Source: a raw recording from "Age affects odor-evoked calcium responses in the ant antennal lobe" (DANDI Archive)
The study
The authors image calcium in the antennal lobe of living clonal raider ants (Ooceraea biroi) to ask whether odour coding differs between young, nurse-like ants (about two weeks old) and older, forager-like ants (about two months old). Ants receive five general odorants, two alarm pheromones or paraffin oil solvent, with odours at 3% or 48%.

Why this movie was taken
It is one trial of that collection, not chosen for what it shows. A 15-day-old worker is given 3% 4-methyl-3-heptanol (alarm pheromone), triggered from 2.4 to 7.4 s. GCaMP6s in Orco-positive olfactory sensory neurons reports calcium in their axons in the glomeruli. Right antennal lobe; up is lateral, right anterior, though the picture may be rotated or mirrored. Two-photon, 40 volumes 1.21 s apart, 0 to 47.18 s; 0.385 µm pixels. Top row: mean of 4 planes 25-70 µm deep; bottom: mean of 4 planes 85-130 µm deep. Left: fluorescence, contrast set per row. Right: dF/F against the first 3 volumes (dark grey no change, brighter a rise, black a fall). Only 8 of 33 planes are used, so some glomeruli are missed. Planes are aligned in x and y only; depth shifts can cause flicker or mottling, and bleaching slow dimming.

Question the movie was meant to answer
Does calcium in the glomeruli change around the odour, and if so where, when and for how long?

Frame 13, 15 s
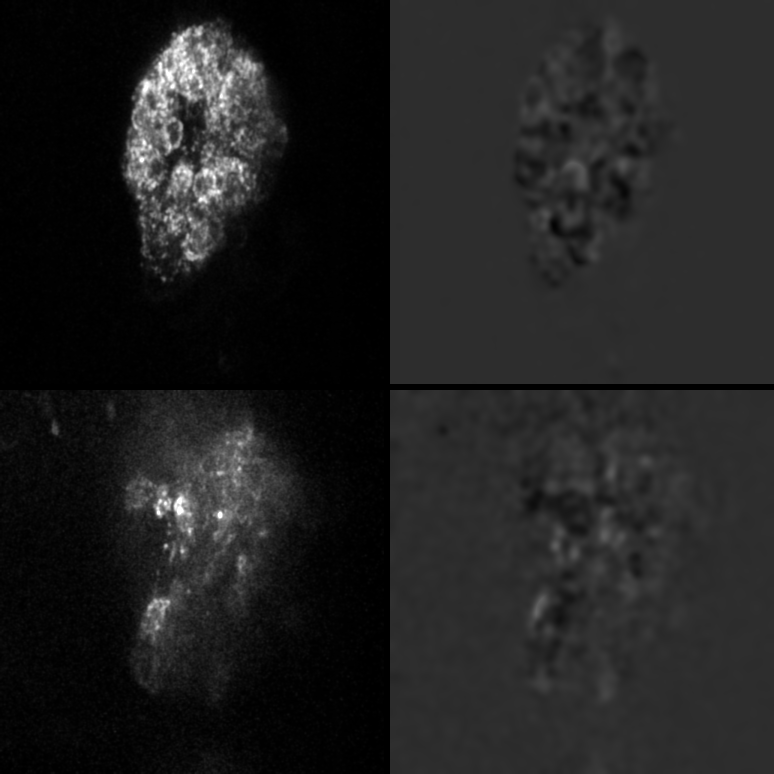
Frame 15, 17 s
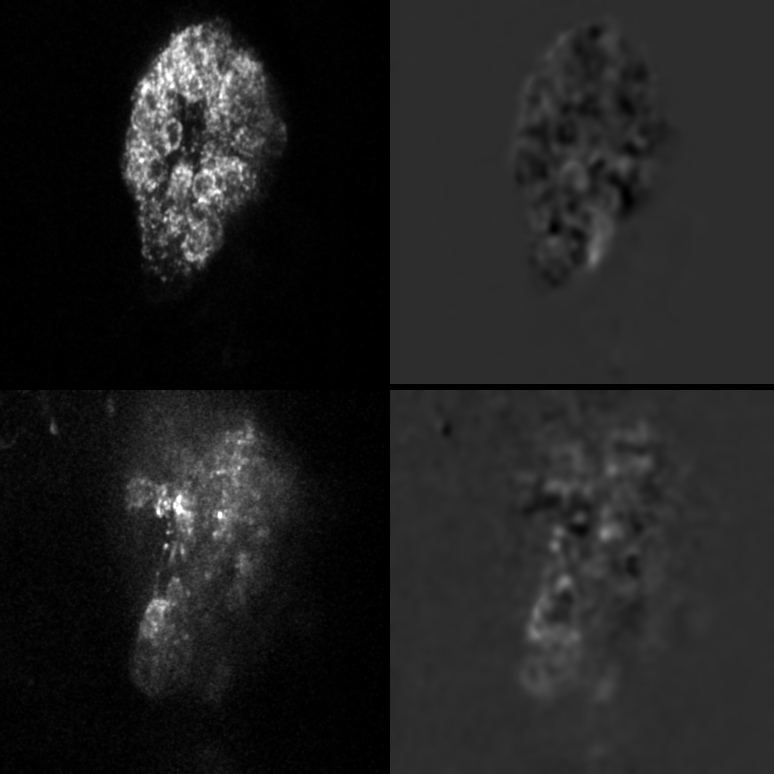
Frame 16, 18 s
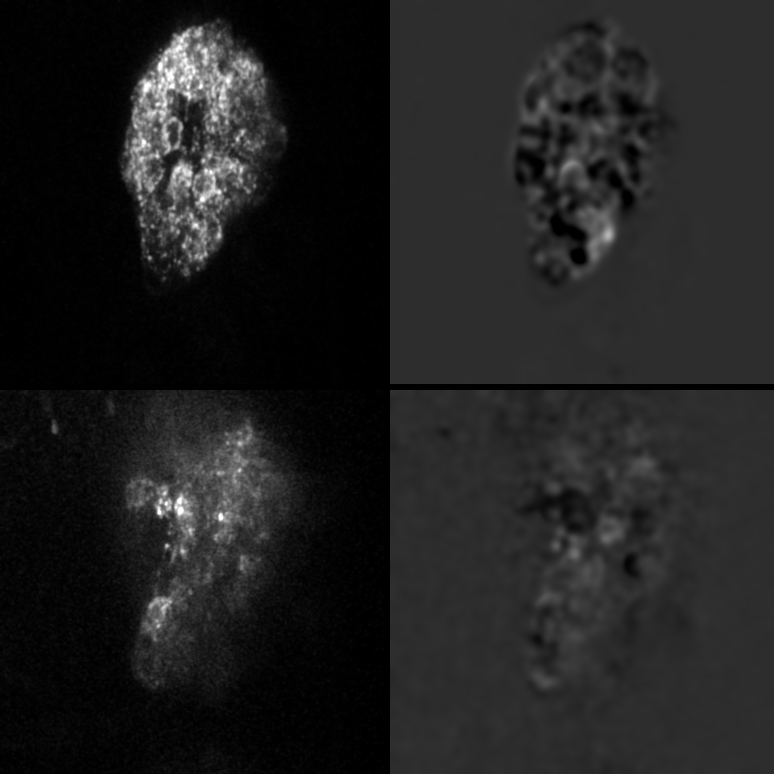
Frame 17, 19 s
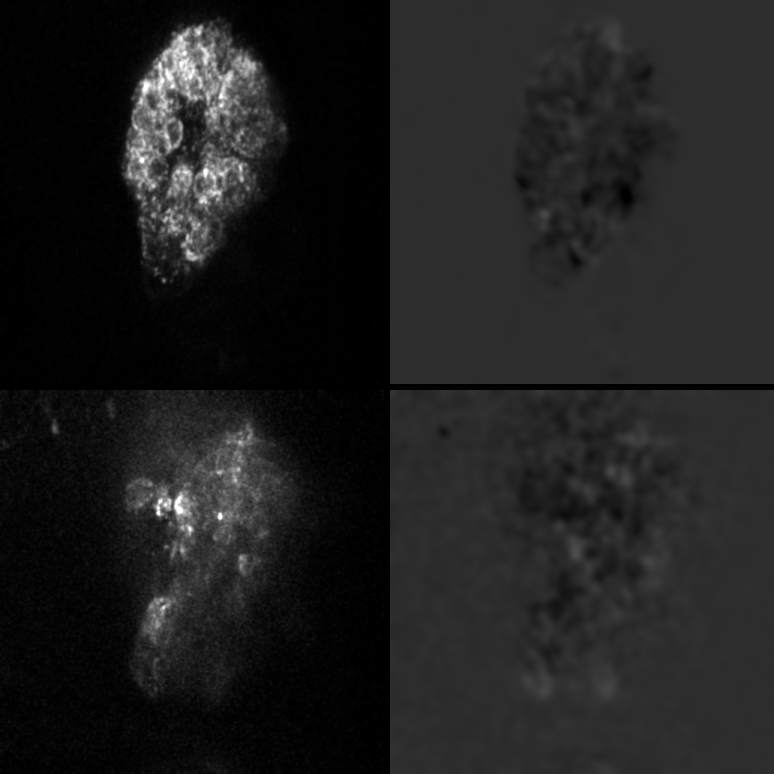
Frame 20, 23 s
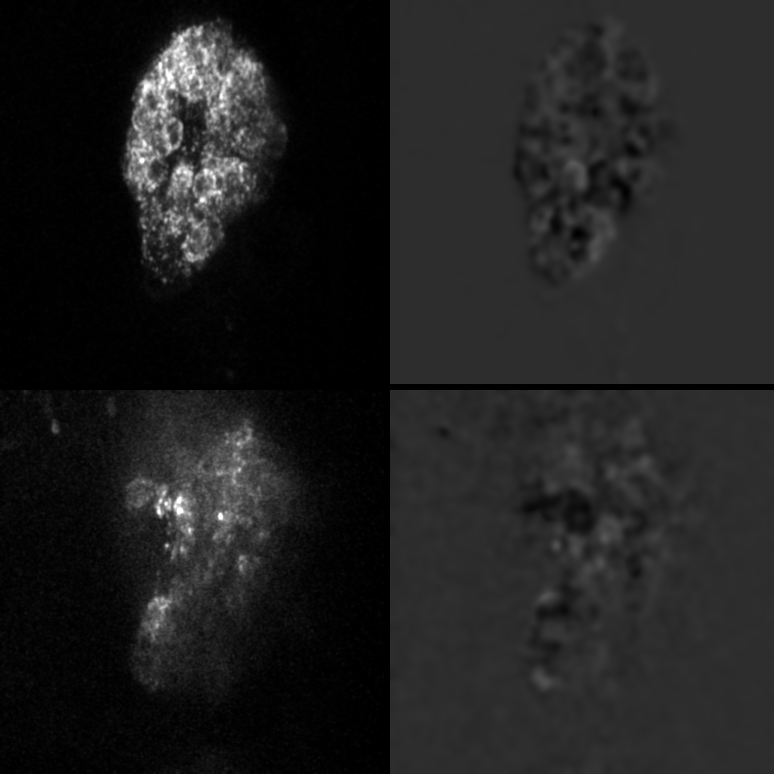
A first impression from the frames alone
Late, prolonged calcium rise in one dim glomerulus after the pheromone. Frames: the patch fills smoothly from about 10 s, is still raised at 15, 17, 19 and 22 s, and is near rest by 27-29 s. The notes measured about 35-40% above rest at 10-15 s, against about 6% in the tissue around it. It is bright when the lobe is close to its starting section (10 s, 19 s) and dims in the strongly displaced section (18 s), the opposite of what a displacement artefact should do. Knowledge: odour-evoked spikes let calcium into sensory terminals, and alarm pheromones are reported to activate few glomeruli in this species. Inference: this is probably a sparse response with a lag of 6-7 s and a decay well past the odour command. Lingering odour, slow terminal calcium, or an earlier onset hidden by the 6-7 s displacement could each explain the timing.

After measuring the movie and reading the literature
A real but ordinary glomerulus response to odour
One dim spot at the tip of a young ant's smell centre brightens a few seconds after the odour valve is triggered and fades over roughly 15 seconds; it did so in both trials of this odour and also with a different odour, so it looks like an ordinary smell response, although no solvent-only trial was available to prove it.

Glomeruli are the small knots where axons of smell neurons meet. The first reader saw one dim knot at the tapered end of a young ant's antennal lobe brighten, late and long, after 3% 4-methyl-3-heptanol. Two decisive controls could not be run: no solvent trial was offered, and only 8 of 33 planes are present, averaged in fours.

Within those limits the brightening is real. The patch climbs to +65-80% at 13-17 s while its surroundings stay between -13% and +20%. The brain moves in depth, and the patch shows it: it dips with its surroundings at 6-7 s and alternates in step with them from about 13 s, so 'smooth' is too generous. Averaged planes can turn such motion into brightness changes. But comparing each response frame with its most similar late section gives a ratio of 1.57, which 0 of 534 control sites match; comparing with pre-odour sections also gives 0 of 534. After removing surrounding brightness and two motion components, 12 of 12 response frames remain above noise. The same pixels brighten in the only other trial of this odour in this ant, in 11 of 12 frames, though displacement there makes section matching poorer.

A sensory response is therefore well supported; a special one is not. By one rule the rise begins at 9.7 s here and at 7.3-8.5 s in the five other movies. This is the latest of six, by one or two volumes. Half-decay is 21.8 s here and 21.8-31.5 s elsewhere. The authors report a 3 s delay in redirecting air and treat frames 1-5 as before the usual response, so much of the lag is probably the experiment. I first thought displacement hid an earlier rise; the patch-to-ring ratio of 0.96-0.99 at 6-7 s gives no support for that. The cause of the long tail is untested.

The site also rises with 3-hexanone in the one trial opened, but that response is broad: 9 of 534 sites rise at least as much, so spill from neighbours is possible. The paper says its six alarm-sensitive glomeruli respond to 3-hexanone in young ants. Two of two other young ants show a rise near the tip, found by searching for a peak, so identity is unproven; the old ant's spot lies elsewhere and is not a repeat.

The nearest known work is the source paper, PMC11265976, which reports sparse alarm-pheromone responses and, by caption, plots their time courses at 48%. What remains is one unidentified site at 3% in one ant.

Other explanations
1. Depth displacement as the whole cause (about 7%). For: alternation in step with the ring; shared dip at f6-7; in the repeat, section matches were weaker (0.954-0.988) because that displacement overlaps the response. Against: matching and regression results above; in the repeat the patch is still +48 to +61% at f25-27 with top-plane correlation 0.992.
2. Solvent, airflow or mechanical response rather than odour (about 2%). Not tested here. Methods say each ant was first confirmed to have constant baseline fluorescence under paraffin oil.
3. A specially delayed, pheromone-specific glomerulus (about 3%). For: latest onset of 6. Against: repeat begins at 8.5 s by the same rule, and the site also rises with 3-hexanone.
4. Lingering odour versus slow terminal calcium or GCaMP6s for the tail: not separable without odour measured at the antenna.
5. Spill from neighbouring active tissue: plausible for 3-hexanone, where 9 of 534 sites rise at least as much in the section-matched test; less likely in the heptanol trials, where the rise is locally strongest.

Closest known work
Nearest: PMC11265976 (opened, the source). Same preparation, age and odour, and the same kind of sparse response; differs in plotting 48% and named glomeruli. Left as new: at most one unidentified site at 3% in one ant. PMC6581506 (opened, passages): Drosophila sensory-axon calcium sustained during long odours; there the stimulus persists. PMC5960692 (opened, passages): odour-specific post-stimulus calcium in fly sensory axons; other species and odours. PMC2841603 (not opened; abstract only): odour maps in the carpenter ant antennal lobe. PMC10334690, tried from memory as the earlier imaging paper, was not in the collection.

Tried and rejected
Displacement as the whole cause: disfavoured by section matching with control sites, motion regression and the repeat. Early onset hidden by displacement: not supported by patch/ring 0.96-0.99 at f6-7. Special timing: disfavoured, though this is the latest onset of 6. Pheromone specificity: not supported; the 3-hexanone rise at the site is +78 to +93% for three placements, so it does not depend on the 12-px registration. Projection, averaging and excerpting: averaging 4 planes 15 um apart can mix neighbouring depths, turn depth shifts into brightness changes and blur one glomerulus with another; it could explain the alternation, but is unlikely to produce the rise in both trials at matched sections. A 3-volume baseline is noisy (patch +9% in volume 2). The movie has all 40 volumes, so time excerpting is not a cause; only 8 of 33 planes are used. Display scaling is excluded, since the rise is in the fluorescence panel.

